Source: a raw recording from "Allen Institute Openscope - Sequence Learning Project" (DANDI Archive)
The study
Head-fixed mice on a running wheel passively watch three 2 s natural movie clips (A, B, C) while two-photon imaging records four visual cortical areas at two depths each. Random-order sessions come before and after training on the fixed order A-B-C. The study asks whether cortical neurons come to predict a learned sequence, and whether this is common to several areas.

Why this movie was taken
It is one unselected excerpt of many, 3 min into a random-order session (clips and grey screen) after three training sessions. Awake female mouse 688426, 153 days old, Cux2-CreERT2;Camk2a-tTA;Ai93(TITL-GCaMP6f); anteromedial visual cortex, 155 µm deep. GCaMP6f in upper-layer excitatory neurons brightens when a cell fires. Left: fluorescence. Right: same field as dF/F over each pixel's clip median, 0% black to +60% white; decreases are not shown and flickering speckle is noise. Stimuli change about every 2 s (grey at 0.8 s, C at 2.8 s, first A at 8.8 s, first B at 22.8 s). Mean running speed is above zero at about 12-30 s and from 48 s. 142 frames, about 0.42 s apart, 0-59.32 s; four raw frames averaged, smoothed, motion-corrected; 1.18 µm per pixel. Single plane; brief events are blurred.

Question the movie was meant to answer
Which cells change in fluorescence, when, and does this relate to the stimuli or running?

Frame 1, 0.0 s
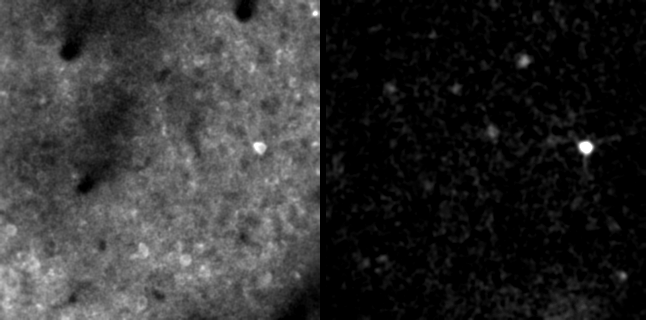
This is a sheet of layer 2/3 in anteromedial visual cortex, a higher visual area, where excitatory pyramidal neurons combine visual input with feedback and behavioural-state signals. When such a neuron spikes, calcium enters through voltage-gated channels and binds GCaMP6f, which brightens within tens to hundreds of milliseconds and fades over roughly a second or less, so each flash reports recent firing, probably often a burst. Many somata appear as faint rings because the indicator is largely kept out of the nucleus. The haze between them is neuropil, the mixed dendrites and axons, and the dark holes and streaks are probably blood vessels, which lack indicator and shadow the tissue below.

The experiment asks which cells respond to the clips, now in random order after training on A-B-C, and whether running changes their activity.

At this moment the mouse is not reported to be running, and activity is sparse. One neuron is strongly active: its soma saturates the dF/F scale, and thin processes, probably its dendrites, are faintly raised around it, consistent with recent spiking that carried calcium into them. A handful of other somata are weakly elevated, either firing little or decaying from earlier activity. Most cells sit near baseline. One frame cannot tie any of this to a stimulus.

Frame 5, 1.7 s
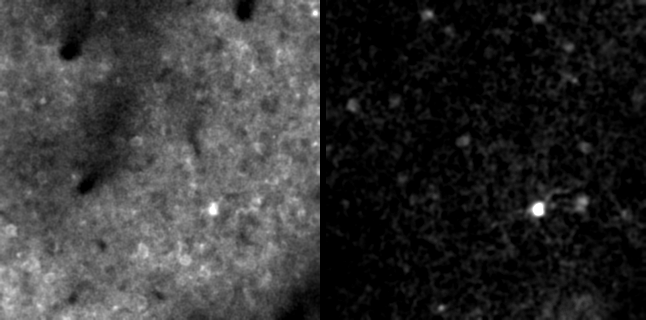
Activity passes from one set of neurons to another instead of persisting. The neuron that was saturated at the start stops its strong firing: its soma drops to a modest level by 0.4 s and is almost at baseline by 0.8 s, the decay expected as pumps clear calcium and GCaMP6f releases it. Its faint processes disappear first, probably because thin dendrites clear calcium quickly and their small signal soon sinks into noise.

The field is nearly silent at 0.8 s, when one grey period simply follows another, so nothing changes on the screen. A soma near the upper edge brightens at 1.3 s, and by 1.7 s a different neuron has gone from baseline to saturation within one frame interval, with a curved process, probably a dendrite, raised beside it. Several other somata are weakly active, and the first cell is slightly raised again. The diffuse background also lifts, which could be neuropil input or slight tissue movement.

This burst comes 2.9 s into an unbroken grey screen, so it is probably spontaneous or driven by internal state, not by a stimulus change.

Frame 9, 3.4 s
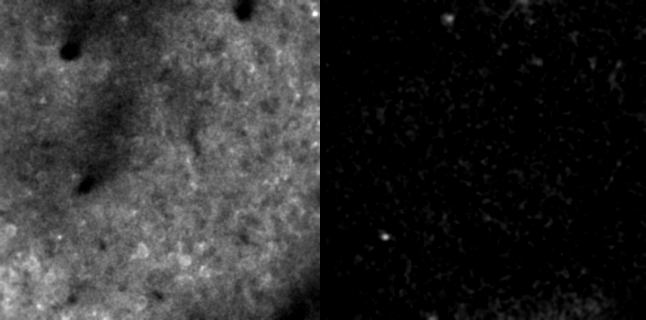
The grey-period burst ends before clip C begins, and the clip's first 0.6 s brings no broad increase in activity. The neuron that fired at 1.7 s stays saturated at 2.1 s, so it probably kept spiking or its calcium was still high. Meanwhile the upper-edge soma brightens further and another soma to the left of the saturated cell rises sharply. This brief overlap suggests shared input or state, but could be chance. All are fading by 2.5 s and near baseline by 2.9 s, consistent with GCaMP6f decay once firing drops. The diffuse lift also subsides before C starts, so C onset did not cause that decline.

After onset, a soma near the left edge is briefly and weakly raised, while a neighbour of the upper-edge cell strengthens by 3.4 s. A spot smaller than most somata also appears, possibly a dendrite crossing the plane. These could be sparse responses to C, but one presentation cannot separate them from spontaneous firing, and suppression below the median would be invisible.

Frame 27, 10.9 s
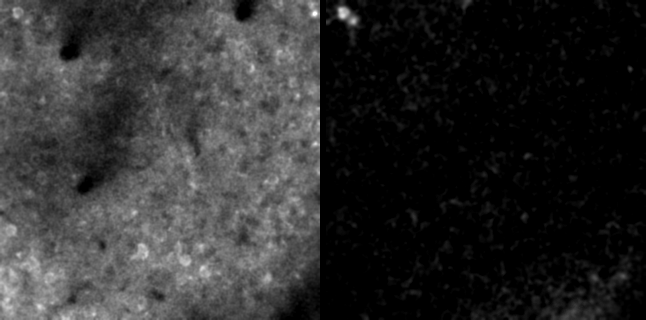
Sparse firing continues to move between neurons, with no field-wide response to the first A clip, although one neuron fires at a fitting delay. The two signals that rose early in C are gone by 4.6 s, and almost no cell stands out then or at 5.9 s, in grey, when only a faint diffuse lift appears, perhaps neuropil input or slight movement. At 6.7 s a soma in the vessel shadow is raised and at 7.2 s a lower-left soma more strongly; both are near baseline by 8.4 s, when a soma beside the vessel shadow is active instead.

A compact left-edge source, either a small soma profile or a dendrite, is weakly raised at 8.4 s and already near saturation at 8.8 s, just as A begins, so A did not start it. By contrast, a soma left of centre flares only at 9.3 s, about 0.5 s after A onset, as a brief visual response would, but one flash cannot show that. A lower-right soma is raised from 9.3 s. By 10.9 s these have faded and two adjacent upper-left somata are bright, almost at the change back to grey, so late A content is likelier than grey onset to have driven them. Their co-activity may reflect shared input. None of this needs running, which has not yet been reported.

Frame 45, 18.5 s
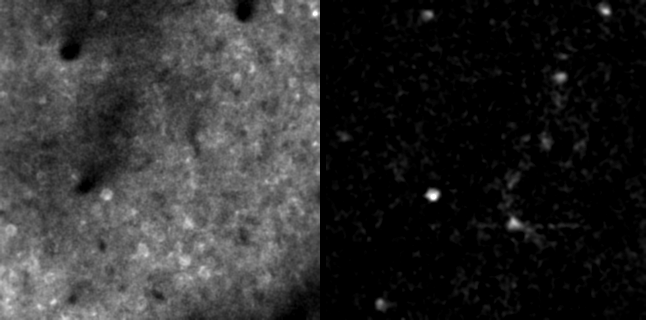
Firing becomes denser as running starts near 12 s, with about four somata active at a time against two before, but the sheet does not switch on as a whole: mostly different small groups take turns. Just before, at 11.4 s, an upper neuron saturates with a branching tree, probably dendrites filled by a strong burst, 0.6 s after A gives way to grey. Two central somata are bright by 12.2 s, curved processes flash near the upper-left vessel at 13.0 s, a right-edge soma saturates at 13.5 s, and a lower-central neuron bursts with lit dendrites at 15.1 s.

Some cells return. A right-side soma active at 14.7-16.0 s is raised again at 17.2 s, and an upper-edge soma from 13.0 s at 18.5 s. A soma beside the lower vessel is saturated at 18.5 s together with a triangular soma; the two also fired together at 2.1 and 14.3 s, suggesting shared input. The straight process beside the triangular soma was also visible at 2.1 s, so it is probably a dendrite.

Running usually raises activity in primary visual cortex, but in anteromedial cortex activity more often falls with running speed while a stimulus is shown (PMC8967903). Several stimuli also change in this interval, so the denser firing cannot be assigned to running.

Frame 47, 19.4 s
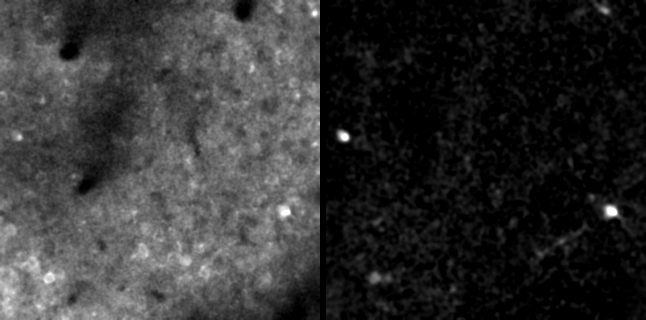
Running continues, and firing moves to two new neurons instead of spreading through the sheet. The saturated soma beside the lower vessel is almost at baseline one frame later, and the triangular soma fades more gradually. Such a quick loss is within what GCaMP6f allows between frames, so it suggests a brief burst that had ended.

Meanwhile a left-edge soma goes from weakly raised to saturated by 18.9 s and stays there, so it probably keeps spiking. A right-side soma is weak at 18.9 s and saturated at 19.4 s. Thin lines nearby, one pointing toward that soma, are probably its dendrites carrying calcium, perhaps from back-propagating spikes. Several other somata rise only briefly.

Clip A replaces C at 18.8 s. The left-edge cell's weak rise precedes it, and the right-side cell's first weak rise is almost at onset, too early for a visual response, although its strong firing at 0.6 s would fit one. One coincidence cannot separate visual drive from spontaneous or running-related firing.

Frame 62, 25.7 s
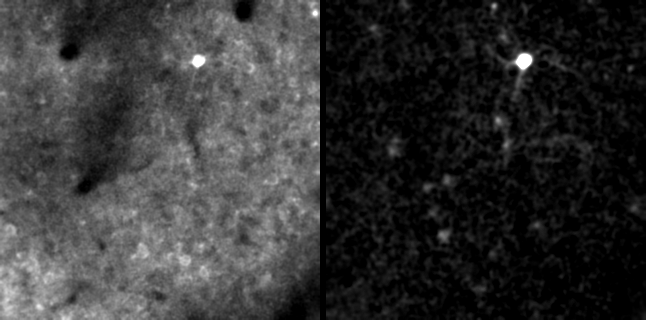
Several neurons fire again within seconds, yet the sheet gives no broad response to the first B clip or to continued running. The left-edge cell is silent by 20.2 s and strongly active again at 23.6 s, about 0.8 s into B. A right-edge soma next to the earlier right-side cell is saturated at 20.2 s, silent at 21.5 s, then bright from 22.3 to 24.4 s, so it probably spikes repeatedly for about two seconds. It was rising by 21.9 s, during C, so B at 22.8 s cannot have triggered it. The vessel-shadow soma fires again at 20.6 s, and an upper-left soma saturates briefly at 22.3 s.

At 24.8 s, when C begins, the field is almost silent. By 25.2 s an upper neuron is saturated with branching processes, probably dendrites filled with calcium during a strong burst, and it is still saturated at 25.7 s. Faint beads below may be the same dendrite crossing the plane, or other cells. Its position and branches match those of the neuron that burst at 11.4 s. That burst followed a change to grey and this one a change to C, so a short delay after a change is shared but a preferred clip is not.

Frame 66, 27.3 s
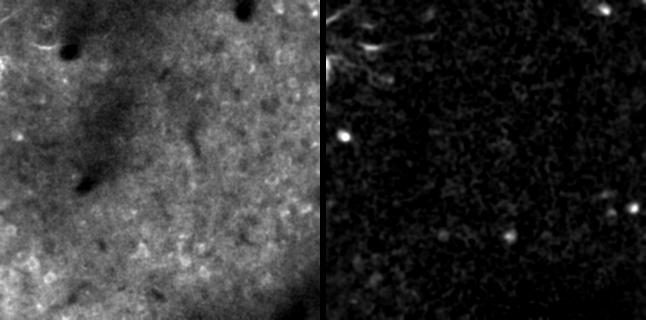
The upper neuron's burst ends and firing passes through two further sets of cells, so activity stays sparse while the mouse runs. Its dendrites fall to about a third of their signal by 26.1 s, whereas its soma fades stepwise until 26.9 s, as expected if calcium clears faster from thin processes. The beads below dim along with those dendrites, modestly favouring the same cell.

A right-side soma and a lower-left soma flare at 26.1 s, then two central-lower somata at 26.5 s; all are fading within a frame or so, consistent with short bursts.

By 27.3 s curved processes near the upper-left vessel are bright and roughly converge on a strong signal at the left edge. The same branches lit up at 13.0 s, so they are probably dendrites of one neuron there that has fired again. Separate left-edge, right-edge and upper-right somata are also strongly active. Clip B, which begins near 26.8 s, could have recruited them, but the processes are already faintly raised at 26.9 s, leaving little time for a visual response.

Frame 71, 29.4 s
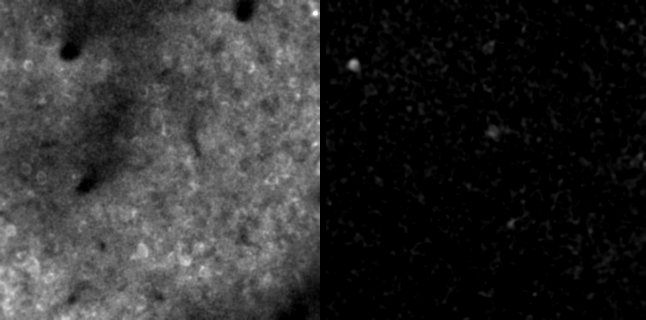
The cluster of firing ends and the sheet falls almost silent although the mouse is still running, so running alone does not keep these neurons active. The upper-left dendrites and the edge source they converged on drop to baseline by 27.8 s. Such a fall within one frame interval fits fast calcium clearance and GCaMP6f decay after a short burst.

The left-edge soma fades over two frames, as expected for GCaMP6f decay, while the right-edge soma stays bright at 27.8 s and is gone by 28.2 s. An upper-left soma flares only at 27.8 s, probably a brief burst.

At 28.6 s, before B repeats at 28.8 s, a few somata and a short row of beads, probably a dendrite, are weakly raised. The soma near the upper-left vessel that fired at 22.3 s brightens clearly by 29.4 s, about 0.6 s after B restarts. This timing permits a visual response, but no broader population joins it.

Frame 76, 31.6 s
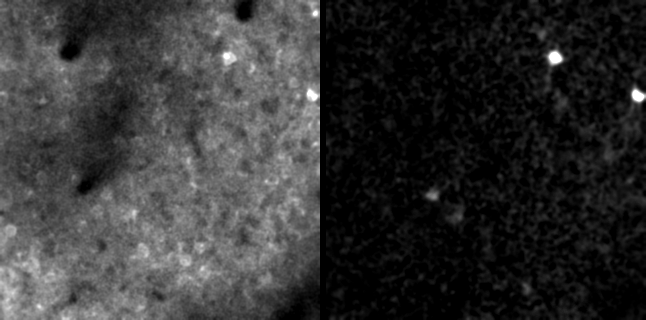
One neuron keeps firing through most of a stimulus while the rest of the sheet is almost silent. The soma near the upper-left vessel is bright from 29.9 to 30.7 s, during the second of two B clips, and nearly gone by 31.1 s, just after the screen turns grey at 30.8 s. This outlasts a brief burst and ends with the clip, so spiking driven by B is plausible, but the same cell had fired during C at 22.3 s and was silent in the B just before.

Firing then passes to a lower-central soma, saturated at 31.1 s with branching processes, probably dendrites carrying burst-evoked calcium. It was already weakly raised at 30.7 s, so the change to grey did not start its activity. By 31.6 s it is fading and a neighbour is weakly active. A right-edge soma and an upper-right soma, both weaker at 31.1 s, are now saturated; their timing permits a response to the clip ending.

Running ended around 30 s, so these new bursts do not need ongoing running. A faint diffuse lift beside them may be neuropil activity or movement.

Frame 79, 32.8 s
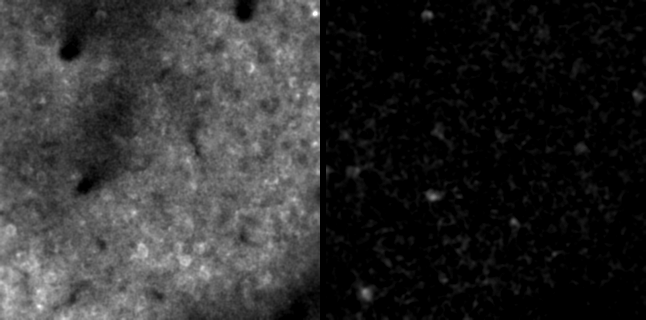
The two right-side neurons stop firing while the grey screen that began at 30.8 s is still on, so their burst was short and not sustained by the blank screen. The right-edge soma starts dimming by 32.0 s, while the upper-right soma stays bright until then, with a thin process below it that is probably a dendrite. Both are modest by 32.4 s and nearly at baseline by 32.8 s, a stepwise decline that fits GCaMP6f decay after spiking drops.

Firing passes to a soma beside the lower vessel, which climbs from weakly raised at 31.6 s to saturated by 32.4 s and then falls sharply. The triangular soma joins it at 32.4 s, with thin processes, including the straight one seen at 18.5 s, that are probably its dendrites. These two neurons, about 100 µm apart, also fired together at 2.1, 14.3 and 18.5 s, so they probably share input. An upper-edge soma follows more weakly. With a blank screen and no reported running, spontaneous or internally driven firing is the simplest explanation.

A lower-left soma rises weakly at 32.8 s, too close to the onset of C to be a response to it.

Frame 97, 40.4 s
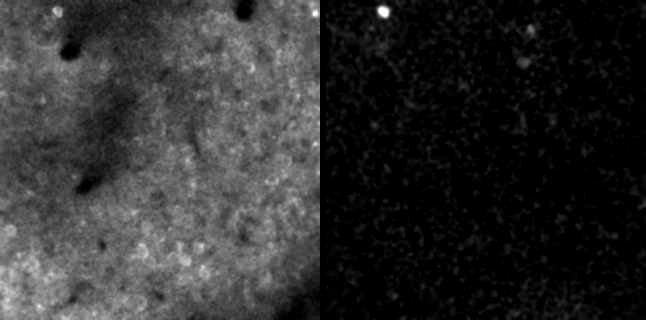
The sheet enters its quietest stretch since running stopped, then isolated groups fire again. The weak activity at 32.8 s has mostly gone by 34.1 s, after a left-edge soma is raised at 33.2-33.7 s; a single soma in the vessel shadow is then bright. Almost nothing is active from 35.3 to 36.2 s, within B, and a bottom-left corner source is raised at 36.6 s.

At 37.4 s, 0.6 s after B repeats, the upper-right and right-edge somata that fired together at 31.6 s are both strongly active again; they are fading by 37.9 s. Their earlier joint burst followed a change to grey, so a short delay after a change may matter more than clip content. At 38.3 s an upper-left soma flares, and the triangular soma and its partner beside the lower vessel rise together once more.

After grey begins at 38.8 s, the upper neuron seen at 25.7 s is active at 39.1-39.5 s without visible dendrites, a weaker burst. The upper-left soma saturates a second time at 40.4 s, about 1.6 s into grey, so it is probably firing spontaneously.

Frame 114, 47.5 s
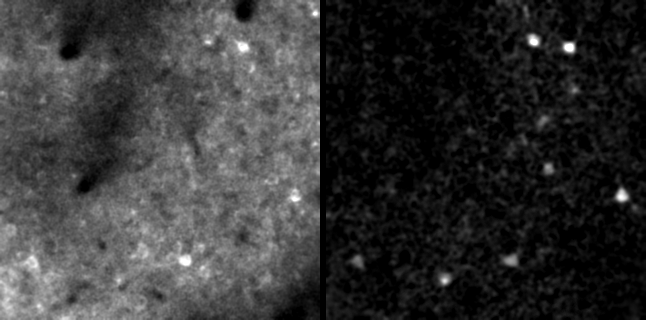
The sheet shows two bouts of co-active firing with only isolated bursts between, while the mouse is still reported as not running. At 41.7 s, 0.9 s after A begins, the upper-right and right-edge pair fires together for the third time, with a lower-central soma and sources at the upper and lower edges. At 42.5 s a close neighbour of the upper-right soma flares with radiating processes, probably dendrites. The lower-central soma stays saturated to 42.5 s, fades through 43.8 s and rises again at 44.2 s, so it spiked repeatedly. The upper neuron fires at 43.3 s, 0.5 s after A repeats.

During the following grey, one lower-left neuron saturates at 45.4-45.9 s with short processes, and little else is active. By 47.5 s two upper somata and a right-side soma are strongly active and several others moderately so, 0.7 s after B begins; several were already rising at 47.1 s. The lower-left cell is raised again weakly.

Shared visual input could explain both bouts. Running is reported only from about 48 s, but pupil size and neuromodulatory input rise before walking starts (PMC5105162), so arousal may contribute to the second. The faint diffuse lift fits neuropil input or movement.

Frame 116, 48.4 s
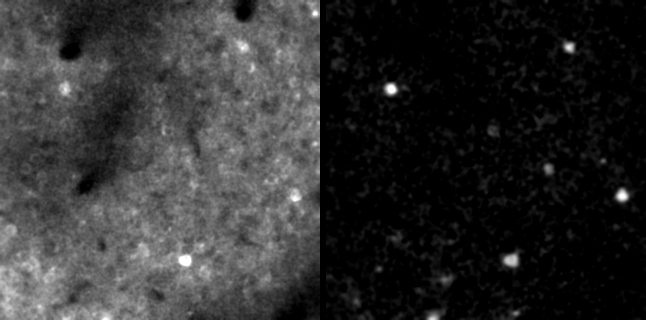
The second bout thins to a few neurons, some of which stay active as running begins near 48 s, so running onset does not recruit the sheet as a whole. One upper soma is almost at baseline by 48.0 s, a brief burst, while its neighbour stays saturated and only dims by 48.4 s. The right-side soma strengthens at 48.0 s, with a faint curved process beside it that is probably a dendrite, and remains bright, so it probably kept spiking.

A soma below the upper-left vessel goes from baseline to saturated by 48.0 s and holds there, about 1.2 s after B began. A different lower-central soma from the one active at 42 s, the cell that burst at 15.1 s, was already raised and brightens again at 48.4 s, and a bottom-edge source appears. Late clip content, movement-related arousal or spontaneous firing could explain these rises, but all precede the change due near 48.8 s.

The diffuse lift falls as running starts, giving no sign of a locomotion-driven neuropil increase, though a small focus shift could contribute.

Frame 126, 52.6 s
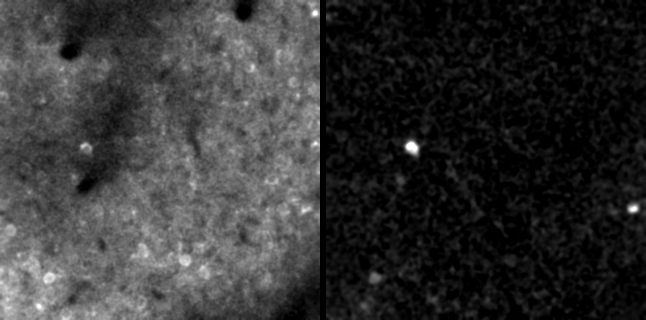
Running continues, yet the sheet stays sparse as firing passes to new neurons and several fire again. The lower-central neuron that was building since 47.5 s reaches its peak at 48.8 s, with calcium in radiating dendrites, just as B gives way to grey. The soma below the upper-left vessel has faded by 49.2 s, when a right-side soma beside the earlier right-edge cell is saturated, with a curved process that is probably its dendrite. A lower-left soma flares at 49.6 s. The right-side cell was already rising at 48.8 s, so only the lower-left one has a delay that fits a response to the clip ending.

The upper-left processes light up again, at 49.2 s and more fully at 50.5 s, in the pattern seen at 13.0 and 27.3 s. This recurrence supports their being dendrites of one neuron at the left edge.

A soma in the vessel shadow rises from 50.1 s, before B starts at 50.9 s, fades by 51.7 s and saturates again by 52.6 s. Like its bursts at 6.7, 16.4, 20.6 and 46.7 s, both come late in a 2 s stimulus. Its neighbour beside the lower vessel goes from silent to saturated 0.4 s after B begins and could be responding to it. These scattered timings favour cell-specific drive or spontaneous firing over a shared running signal.

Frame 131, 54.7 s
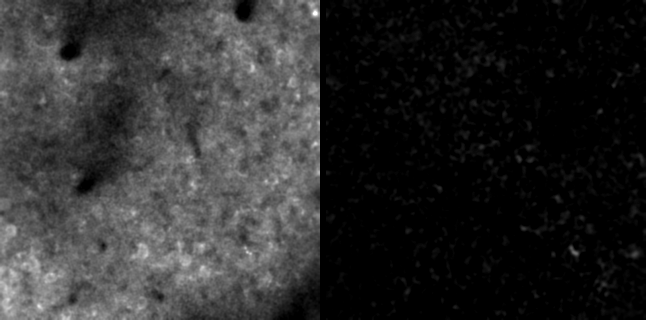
A brief, moderate co-activation of several neurons gives way to near silence while the mouse keeps running, so locomotion again fails to sustain firing. The vessel-shadow soma stays saturated through 53.0 s, fades by 53.4 s and is gone by 53.9 s, a decay consistent with GCaMP6f after its second burst. The saturated right-edge soma drops within one frame.

At 53.0 s, only 0.1 s after B repeats at 52.9 s, a few new somata are raised. One to the left strengthens by 53.4 s as more join across the sheet, including a compact source near the bottom edge. A shared visual response is plausible for the later ones, but the first rises are too early for it.

All are near baseline by 53.9 s and none is active at 54.7 s. The falls are as quick as those of single cells at rest, and resting somata keep their brightness and sharpness, so the silence is probably a real pause in firing and not a loss of focus. It shows that shared drive can lapse within one clip. The small curved lower-right signal could be a dendrite.

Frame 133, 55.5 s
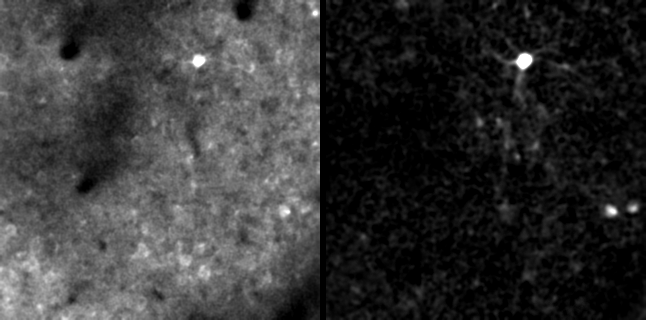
The sheet leaves its quiet spell through strong firing in three neurons while the mouse keeps running. The right-edge soma is bright by 55.1 s, only about 0.2 s after C begins at 54.9 s. It is fading by 55.5 s as its right-side neighbour brightens, so their activity overlaps but peaks in sequence.

An upper soma, modestly raised at 55.1 s, is saturated by 55.5 s, with fine branches and a thicker process extending below. These are probably dendrites filled with calcium by a strong burst. It is the upper neuron that burst at 11.4 and 25.2 s: the position and branches match, and beads below light up with it again, further favouring one dendritic tree. Two of its three full bursts fall in C, but the first came in grey, it fired more weakly in grey at 39.5 s and in A at 43.3 s, and it was silent in four other C clips. A preferred clip segment is therefore unlikely. What these events share is a start 0.2-0.6 s after a stimulus change, so a response to change itself is plausible.

The background also recovers from its low at 54.7 s, consistent with renewed input to the neuropil.

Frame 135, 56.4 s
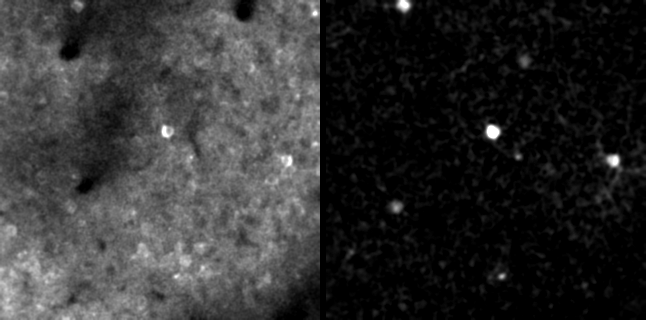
The upper neuron's burst ends and strong firing passes to new cells while the mouse keeps running. Its branches are at baseline by 56.0 s, whereas its soma dims in steps and is only faint by 56.4 s, the same order as after its 25.7 s burst. The beads below again vanish with the branches, which further supports one dendritic tree. The right-side pair also fades.

A central soma goes from baseline to saturated by 56.0 s and stays there, so it probably keeps spiking. Its bright ring fits calcium-bound GCaMP6f in cytoplasm around a dimmer nucleus. A soma below the upper-left vessel flares only at 56.0 s, while an upper-edge soma strengthens through 56.4 s. Another right-side soma then appears with radiating processes, probably its dendrites.

These rises come 1.2-1.6 s after the change due near 54.8 s and before the next. Late clip content or spontaneous firing could explain them, and their staggered timing argues against one shared running signal.

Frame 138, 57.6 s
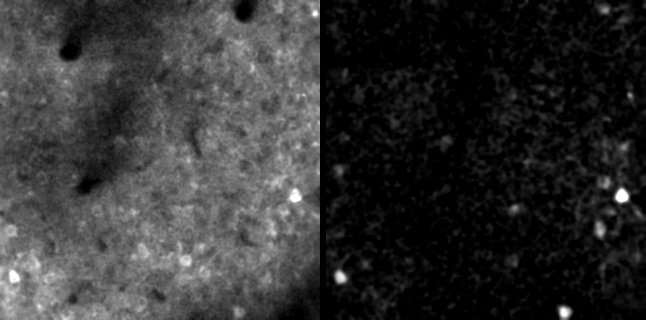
Firing passes from the previous group to a new, loosely co-active one while the mouse keeps running. The central neuron has stopped strong firing by 56.8 s, when its soma is only weakly raised. The right-side soma stays bright then but has lost most of its radiating processes, again fitting faster calcium clearance in dendrites, and is near baseline by 57.2 s.

Two neurons, one lower on the right and one near the upper-right edge, are weakly raised at 56.8 s, saturated at 57.2 s and faint by 57.6 s. The next change is due near 56.8 s, so it probably did not start their firing. By contrast, a close neighbour of the lower right-side cell, a lower-left soma and a bottom-edge soma first rise at 57.2 s and are bright by 57.6 s, which permits a visual response. The adjacent right-side cells may share input, but they peak in turn. A faint diffuse lift could be neuropil activity or movement.

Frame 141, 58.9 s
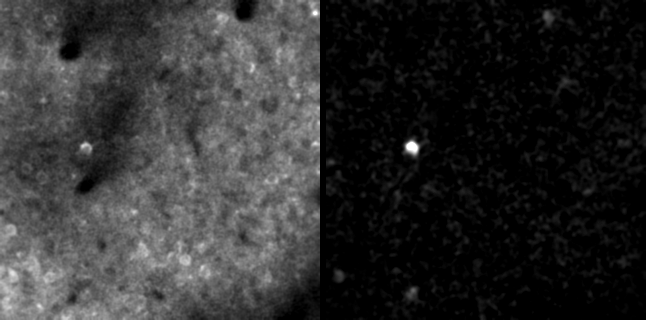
Firing again passes from one small group of neurons to another while the mouse keeps running. The lower-left neuron peaks at 58.1 s with short processes, probably calcium-filled dendrites, then dims in two steps. The bottom-edge soma is nearly at baseline by 58.1 s, and the right-side soma fades more gradually.

A neuron beside the upper-right vessel, silent at 58.1 s, is saturated at 58.5 s. Its radiating tree, probably basal dendrites lying in this plane, fits a strong burst whose back-propagating spikes carried calcium into the branches. By 58.9 s the tree is gone and the soma is only faint, so the burst was probably short.

The vessel-shadow soma also rises by 58.5 s but is brighter at 58.9 s, so it probably kept spiking. Both began about 1.6 s after B started at 56.9 s and before the change due at 58.9 s, which therefore did not trigger them. For the vessel-shadow cell this repeats a pattern: its earlier rises, in grey, A and B, also came in the last third or so of a stimulus. It may track elapsed time within the regular 2 s rhythm, but it was picked from about 80 cells and chance remains possible.

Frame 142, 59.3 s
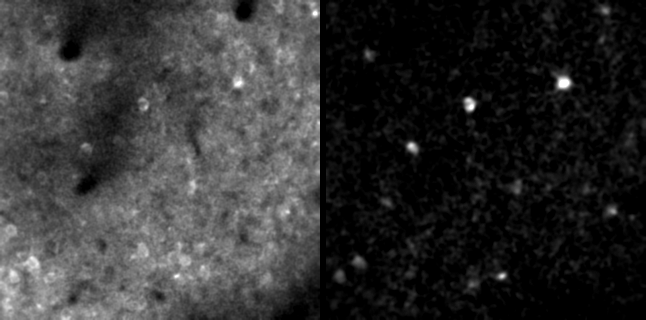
The sheet ends with another loose co-activation, as several neurons begin firing about 0.4 s after clip B gives way to grey at 58.9 s, while the mouse keeps running. A soma in the upper central field goes from baseline to strongly active, its bright rim and dimmer centre fitting calcium-bound GCaMP6f around the nucleus. A soma below the upper-right vessel saturates with short processes, probably proximal dendrites. A faint branched signal already lay there at 58.9 s, so its activity may have begun almost at the change, too early for a visual response. These two cells were also raised together at 17.2 and 21.0 s, which suggests shared input. Several other somata and a compact bottom source rise more weakly. A response to the clip ending is plausible, but the movie stops before it can be tested.

The vessel-shadow soma dims while staying raised, as expected if its firing drops and calcium clears, and the neuron beside the upper-right vessel is back at baseline.

Across the clip, sparse, changing groups fire with or without running, more of them during running, and new firing is most frequent 0.4-0.8 s after a stimulus change. No cell follows one clip reliably over its five to nine presentations, so neither tuning nor sequence prediction is shown.

